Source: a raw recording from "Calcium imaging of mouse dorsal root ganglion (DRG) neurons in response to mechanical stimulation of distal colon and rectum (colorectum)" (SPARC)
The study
The authors image whole DRGs, ex vivo and still connected to the colorectum, to characterise how colorectal sensory neurons respond to mechanical and chemical stimuli and where in the ganglia they lie.

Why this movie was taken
It is one of many recordings across ganglia, mice and stimuli, not chosen for what it shows. L1 DRG, female mouse, 18.5 weeks, zymosan group. VGLUT2 sensory neurons express GCaMP6f (brighter when calcium rises); widefield. The stimulus, read from the file name, is fluid flow along the colorectal lining (mucosal shear); onset is not recorded. Only a small share of the neurons serve the colon. Top: fluorescence as deposited, reduced in size. Bottom: same field, aligned, each spot's rise over baseline relative to its surroundings (black none, white 4%), lightly smoothed; it hides field-wide changes, and movement, focus shifts or debris can light it up; rings or crescents are probably dust. 175 frames, 0 to 34.8 s, one in 12 kept, so brief events may be missed. Scale unknown; the record's pixel size and frame rate don't fit this file.

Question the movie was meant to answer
Do any neurons in this ganglion change calcium during mucosal shear, and if so, which and when?

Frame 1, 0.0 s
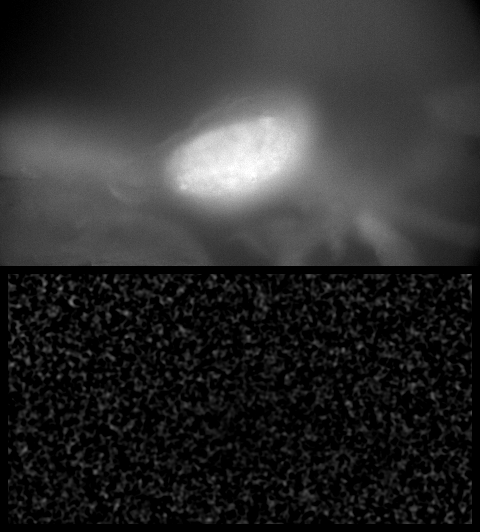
The L1 dorsal root ganglion holds the cell bodies of sensory neurons whose axons run out to the body and into the spinal cord. Here VGLUT2 neurons packed with GCaMP6f make the ganglion a bright oval, while the dimmer bands leaving both ends are probably the root and spinal nerve, where only thin axons carry the indicator. Most of these neurons serve skin, muscle or other organs, and only a few should reach the colorectum.

When fluid shears the mucosa, nerve endings there may be deformed directly, or be excited by epithelial cells that sense the flow. From other work, spikes that invade the soma open voltage-gated calcium channels, so a responding neuron should brighten quickly and fade over a second or more as calcium is cleared. Zymosan is used to provoke or sensitise colonic afferents, so this animal's endings may be unusually excitable, though one recording cannot test that.

At present the ganglion looks quiet. Its steady glow reflects indicator content and resting calcium, and a few brighter points near its margin could be neurons with more GCaMP6f or higher resting calcium. The rise map shows only noise-like speckle over the ganglion, with no soma-like spot; the small crescent outside it is probably dust.

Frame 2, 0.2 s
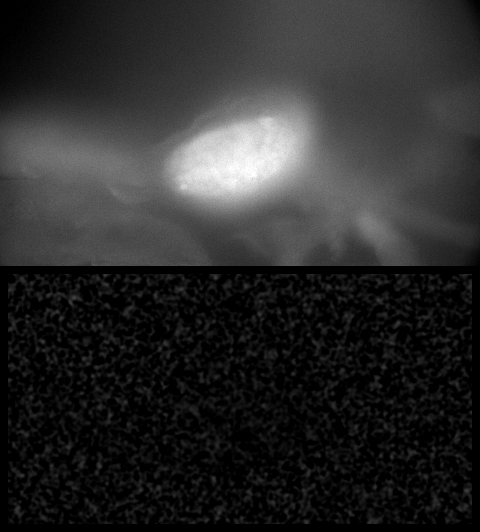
The ganglion's neurons stay at rest over these 0.2 s: no cell body stands out in the rise map, and the ganglion's glow and the brighter points at its margin look the same. The speckle has rearranged and dimmed across the whole field, including where there are no neurons, so it is noise rather than calcium moving in cells.

This says little about shear sensitivity, because flow may not have started. Even if it had, spikes would need to reach the soma and let in enough calcium for GCaMP6f to brighten, which in other neurons takes tens to hundreds of milliseconds. A single spike in one colonic neuron could also be lost in the out-of-focus glow of its many neighbours. For now, these frames serve as a quiet reference: a real response should be soma-sized, lie within the ganglion and persist over several frames.

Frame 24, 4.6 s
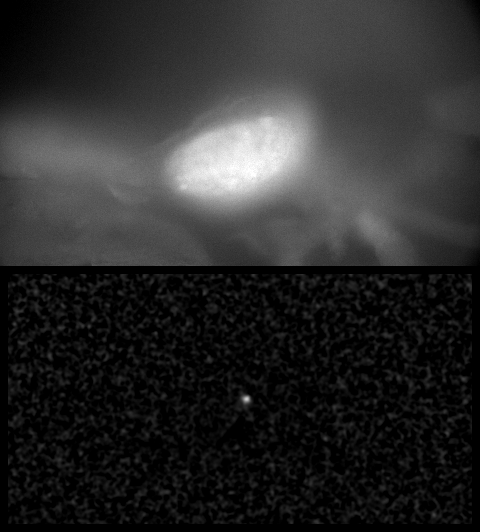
One neuron inside the ganglion has switched from rest to a sustained calcium rise. A compact, roughly soma-sized spot, absent at 2.4 s, is clear by 3.2 s and still bright at 4.6 s. It stays in one place within the ganglion, toward one long edge, as expected of a cell body rather than drifting debris. Its rise is only a few percent, probably because out-of-focus glow from neighbours dilutes it, so the raw ganglion looks unchanged.

Spikes arriving along its axon probably opened voltage-gated calcium channels in the soma. The fast onset and lack of obvious fading over about 1.4 s suggest a burst or continuing firing, although slow calcium clearance from a large soma could also hold the signal up. No other neuron lights with it, so one afferent was recruited rather than the whole ganglion. This could be a colonic neuron sensing shear, but with no recorded flow onset, spontaneous firing remains possible.

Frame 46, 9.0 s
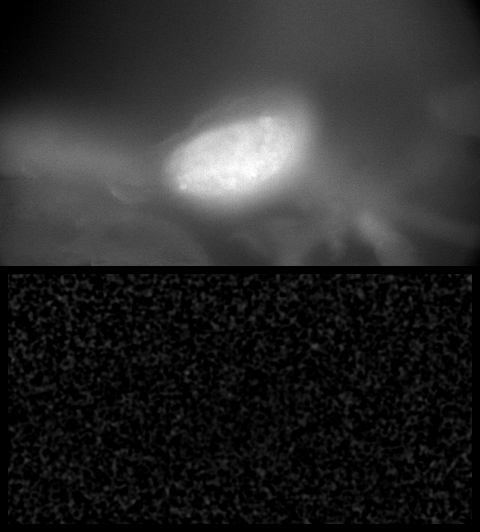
The responding neuron is returning to rest, its calcium falling back within about three seconds. Its soma is clearly dimmer by 5.4 s, still visible at 6.0 s, only faint at 6.8 s and lost in the noise from 7.6 s through 9.0 s. The spot fades in place, which supports a calcium transient in a fixed cell body over drifting debris.

Firing probably stopped or slowed sharply around 4.6 to 5.4 s, letting membrane pumps, the endoplasmic reticulum and mitochondria clear the calcium. GCaMP6f itself usually dims within a fraction of a second to about a second, so the longer tail suggests slow clearance from the soma or a few late spikes. A brief burst now fits better than the continuing firing suggested earlier.

If flow continues, the ending may have adapted; equally, the flow may have ended or the burst been spontaneous. No other neuron joined, so any recruitment so far is limited to one detectable cell.

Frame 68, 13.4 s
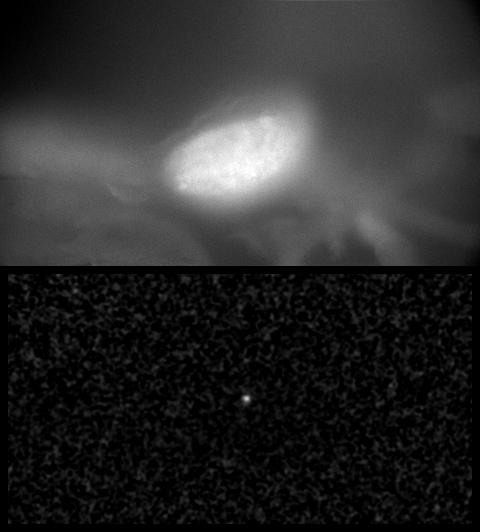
The first neuron raises its calcium again after a few quiet seconds, just after another cell has begun a much weaker rise. The first is still at rest at 9.8 s, faint at 10.2 s, about half-way up by 10.4-10.6 s, highest near 11.8 s and still bright at 13.4 s. Its spot falls on the earlier one to within a small fraction of a soma width, so it is almost certainly the same cell.

The signal builds over roughly 1.5 s and then holds. Since the first transient faded within about three seconds, this plateau probably needs repeated spikes reloading the soma with calcium. The dip near 12.8 s, to about three quarters of the peak, could reflect uneven firing.

If so, its ending did not stay silenced by adaptation. Renewed flow, colonic contraction or intrinsic bursting could each explain a second episode, and without flow timing they cannot be separated.

Near the opposite long edge, a soma-sized patch appears by about 9.2-9.6 s, before the first neuron restarts, and comes and goes in one place until about 11.6 s, with flickers later. At less than a third of the first neuron's signal it is probably a second, weakly active neuron, whose few spikes barely rise above its neighbours' glow.

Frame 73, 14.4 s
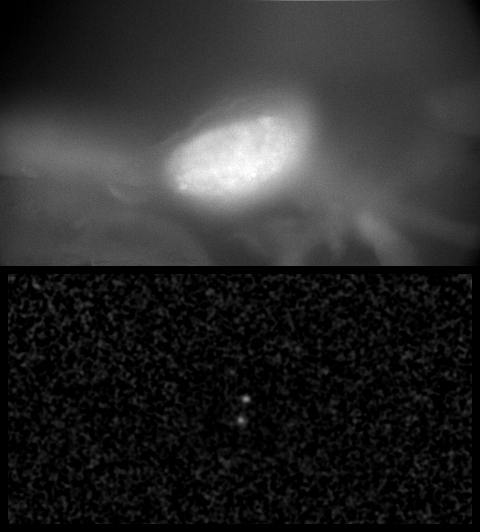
A central neuron has now started to respond, about three spot-widths from the first. Its soma is barely above noise at 13.8 s, distinct at 14.0 s and brighter at each step to 14.4 s. This rise over about 0.6 s fits spikes progressively loading the soma with calcium. It is a different cell from the weak one near the opposite edge, which only flickers close to the noise here.

Meanwhile the first neuron dims but stays clearly active, so its firing has probably slowed and calcium clearance now exceeds entry. The two cells' opposite trends argue against a shared focus shift or movement.

DRG neurons rarely synapse on each other, so both may be answering a common colorectal stimulus, with flow reaching their endings at different times or the central one having a higher threshold. Coupling through satellite glia is possible but less likely across this gap, and coincidental spontaneous firing cannot be excluded.

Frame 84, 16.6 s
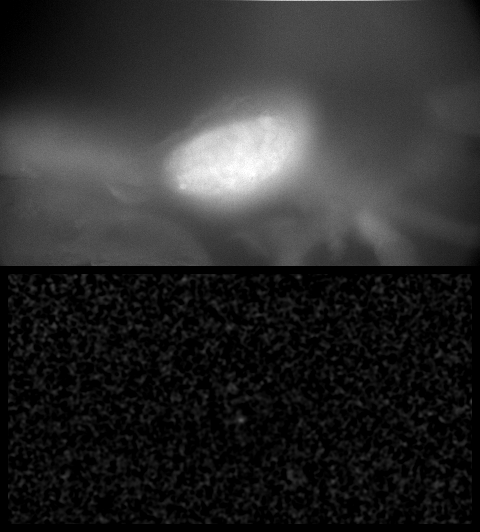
The first and the central neuron are now clearing their calcium, each on its own schedule. The first, toward the long edge, fades steadily from 14.4 s, is only faint by 15.6-15.8 s and is close to noise by 16.6 s. The central one peaks near 14.6 s, then declines unevenly and at 16.6 s still holds roughly half of its peak rise.

The central cell shows no long plateau, so it probably fired one main burst, although its uneven fall leaves room for a few late spikes. The first was likely reloaded by spikes for a couple of seconds. The first cell's fall takes roughly as long as after its earlier episode. That favours slow clearance from the soma over late spikes as the cause of its tail, and fits the same neuron responding twice.

Their overlapping activity is compatible with a shared colorectal stimulus that ended or to which the endings adapted, but without flow timing it could be coincidence. The weak cell near the opposite edge flickers near the noise until about 16 s. No new neuron is convincing.

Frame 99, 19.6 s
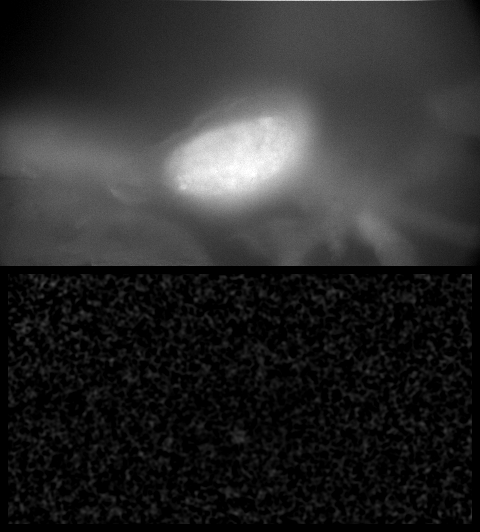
Activity passes to a new neuron: the central cell finishes clearing its calcium while a third site, on the far side of it from the first neuron, begins to rise. The central soma brightens briefly at about 16.8-17.0 s, is still visible at 18.0 s and sinks toward noise by about 19 s. That small rebound suggests a few late spikes, so its tail of more than three seconds is not slow clearance alone.

The new rise is weak at 18.6 s, clearest at 19.0-19.2 s and dimmer but present at 19.6 s. It lies more than five soma widths from the first neuron, which stays at rest, and about two and a half from the central one, so it is a separate cell rather than a repeat. Its signal is dimmer and about one and a half times as broad as the other two. It may be a deeper, blurred soma, a larger neuron, or two close neighbours; fewer spikes would explain the dimness but not the breadth.

A moving wave of excitation is unlikely to explain this order, since DRG neurons rarely synapse on each other. Endings reached by the flow at different times, different thresholds, or independent spontaneous firing fit better.

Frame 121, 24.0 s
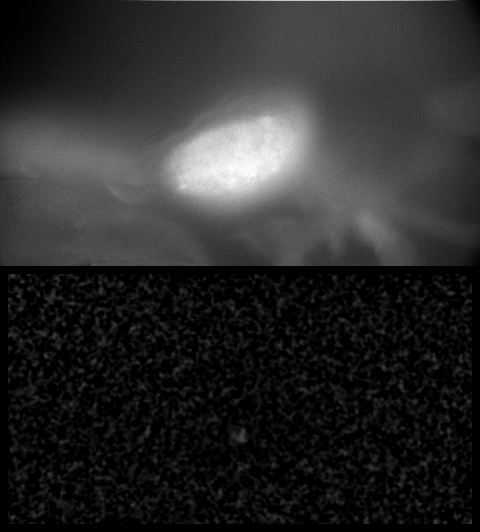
The broad-signal neuron beyond the central one keeps a low calcium level and then reloads. Its soma weakens after 19.2 s but never returns to baseline, rises again from about 22.0 s, is clear by 22.6-22.8 s, dips near 23.6 s and is bright again at 24.0 s, always in the same place. The first and central neurons faded to noise after their bursts. Sparse spikes probably held calcium up here before denser firing raised it again. An adjacent cell, blurred into the same spot, could also contribute.

This second rise comes three to four seconds after the first, too few events to call a rhythm. Irregular firing, or an ending responding to uneven flow or contraction, fits.

The first neuron stays at rest and the central one shows no convincing new rise, so whatever drives this cell is not recruiting the others already seen. About five soma widths away, toward one end of the ganglion, a faint soma-sized spot appears at 23.2 s and lasts until about 24.0 s. Its rise is under one percent and comes once, so it may be another neuron firing very few spikes, but it is only a candidate.

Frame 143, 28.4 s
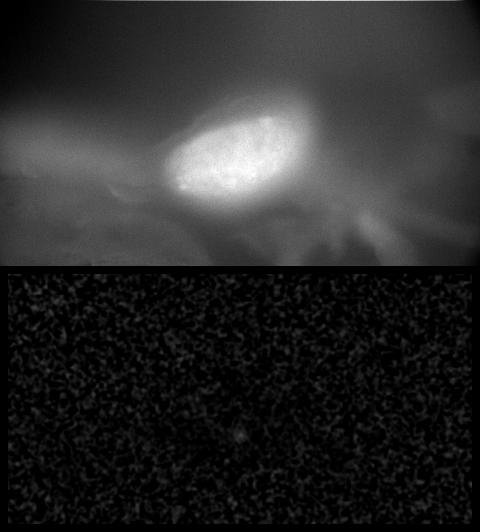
The broad-signal neuron holds its calcium up far longer than either of the other bursting cells did. Its soma is strong to about 27 s, weakens slightly and unevenly, and remains distinct in the same place at 28.4 s, nearly six seconds after its second rise became clear. The first neuron fell to noise within about three seconds, so slow clearance alone fits poorly, although clearance may differ between cells. Spikes probably kept arriving, letting in almost as much calcium as the pumps removed.

In parvalbumin DRG neurons, transients after trains of more than 50 spikes can show a plateau during their decay (PMC6709205), so one long burst could also contribute. A slow focus shift is less likely, because the rest of the ganglion does not share the rise.

This cell may be a slowly adapting ending under continuing flow, whereas the first and central neurons fired in bursts. Zymosan-induced excitability or ongoing spontaneous firing could do the same. Those two show no convincing rise. The weak cell near the opposite edge may flicker at about 27.2-27.8 s, close to the noise.

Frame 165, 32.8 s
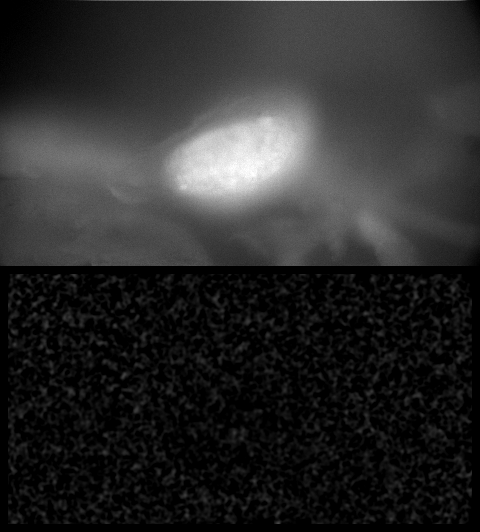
The broad-signal neuron keeps a low, uneven calcium plateau and then drops part of the way toward rest. Its soma stays weakly raised from 28.4 s, sags near 29 s, is distinct again near 31.2-31.4 s, then becomes faint by 32.0 s and barely separable from noise at 32.8 s. Averaged over about a second, it still lies somewhat above its level before it became active.

Such a plateau fits sparse spikes topping up calcium against steady extrusion, although the smaller dips may be noise. Firing probably slowed after about 31.4 s. The drop takes under a second, which argues against failing clearance in this soma and suggests that continuing entry had kept the signal up.

The ending may have adapted, lost its stimulus or simply paused. The first and central neurons stay silent. The weak cell near the opposite edge flickers for a few frames at about 29.6 s and perhaps again near 32 s, in the same place each time, as expected of single spikes or very short bursts close to the detection limit.

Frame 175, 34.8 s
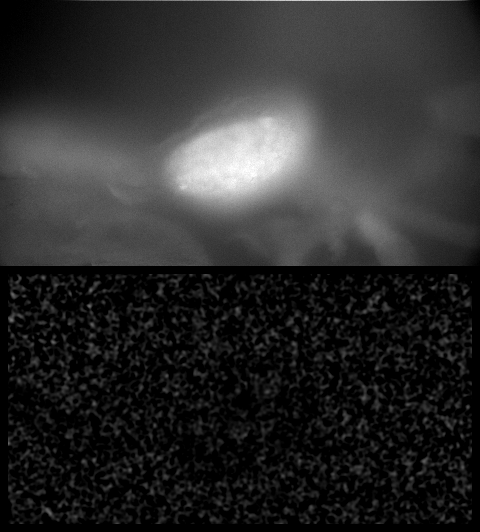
The neuron near the opposite long edge now fires its clearest burst as the recording ends. Its soma is faint at 33.0-33.2 s, brightest at 33.6-34.0 s and fading by 34.4-34.6 s. The spot is compact, as sharp as those of the first and central neurons, and sits exactly where the weak patch flickered at about 9-11.6 s. It is therefore probably the same cell, now spiking enough to stand out. It lies about nine soma widths from the first neuron, so it is not that cell returning.

The broad-signal neuron, four soma widths away, is active too. It brightens at 33.2 s, dips near 33.6 s and brightens again at about 34.2 s. It dips while the other peaks, which argues against a focus shift and suggests separate spike trains. Both could share a colorectal stimulus but encode it differently.

The first and central neurons show no rise. By 34.8 s the burst is nearly gone and the broad signal is barely visible, but stronger noise in the last frame makes return to rest uncertain. Four neurons have changed calcium in all; without flow timing, shear sensitivity remains unproven.

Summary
This L1 ganglion houses cell bodies of sensory neurons. Spikes from peripheral endings that invade a soma open voltage-gated calcium channels, GCaMP6f brightens, and pumps and internal stores then clear the calcium. Most neurons showed no detectable change, as expected if few serve the colon.

At least four separate neurons were active, largely in sequence. A first neuron, toward one long edge, rose from about 2.4-3.2 s and faded by 7.6 s; it rose again from 10.2 s and was near noise by 16.6 s. A central neuron rose from 13.8 s and faded by about 19 s. A third site beyond it, dimmer and broader, became clear at 18.6-19.2 s, reloaded at 22.0-22.8 s and held a long, uneven plateau to about 31.4 s, then stayed weakly active to the end. A fourth neuron, near the opposite long edge, flickered weakly at 9.2-11.6 s and fired clearly at 33.2-34.4 s. A brief spot at 23.2-24.0 s is a candidate fifth. Irregular spike bursts explain this best, but spikes were not recorded.

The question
The movie answers this partly. It clearly shows neurons changing calcium during the recording. The first is raised at about 2.8-7.2 s and 10.2-16.2 s (see 4.6 and 13.4 s), the central one at 13.8-18.4 s (14.4 and 16.6 s), the broad one from 18.6 s almost to the end (24.0 s), and the fourth at 33.2-34.4 s, with weaker evidence at 9.2-11.6 s. After about 17 s the first neuron is silent. The 0.0 s frame shows a quiet interval, and at 9.0 s no response is convincing. The movie cannot show that shear caused these rises, because flow onset is unknown and there is no confirmed pre-flow baseline or no-flow control.

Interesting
1. The active neurons take turns rather than firing together. Their endings could meet the flow at different times or have different thresholds, or they could fire spontaneously. I am confident the four sites are distinct cells, since they lie two or more soma widths apart, but unsure all serve the colon. Colonic retrograde tracing with repeated, timed flow would test this.

2. The first, central and broad-signal neurons show no rise in a recording of the same field, probably during colorectal distension, in which other cells light up. In lumbosacral ganglia, mucosal afferents answer shear but not distension (PMC6513768), so these could be mucosal afferents. The candidate fifth lies within about half a soma width of the cell most active in the distension recording, and the fourth flickers weakly there. My confidence is high for the difference between recordings but low for the class. Repeating both stimuli with known onsets would test it.

3. The broad-signal cell holds its calcium for about ten seconds, whereas the others fire bursts that clear in a few seconds. It may be a slowly adapting ending, a more excitable cell after zymosan, or two blurred neighbours. My confidence is high for the prolonged signal and low for its cause. Two-photon imaging would separate neighbours, simultaneous spike recording would separate firing from clearance, and matched saline-treated mice would test zymosan.

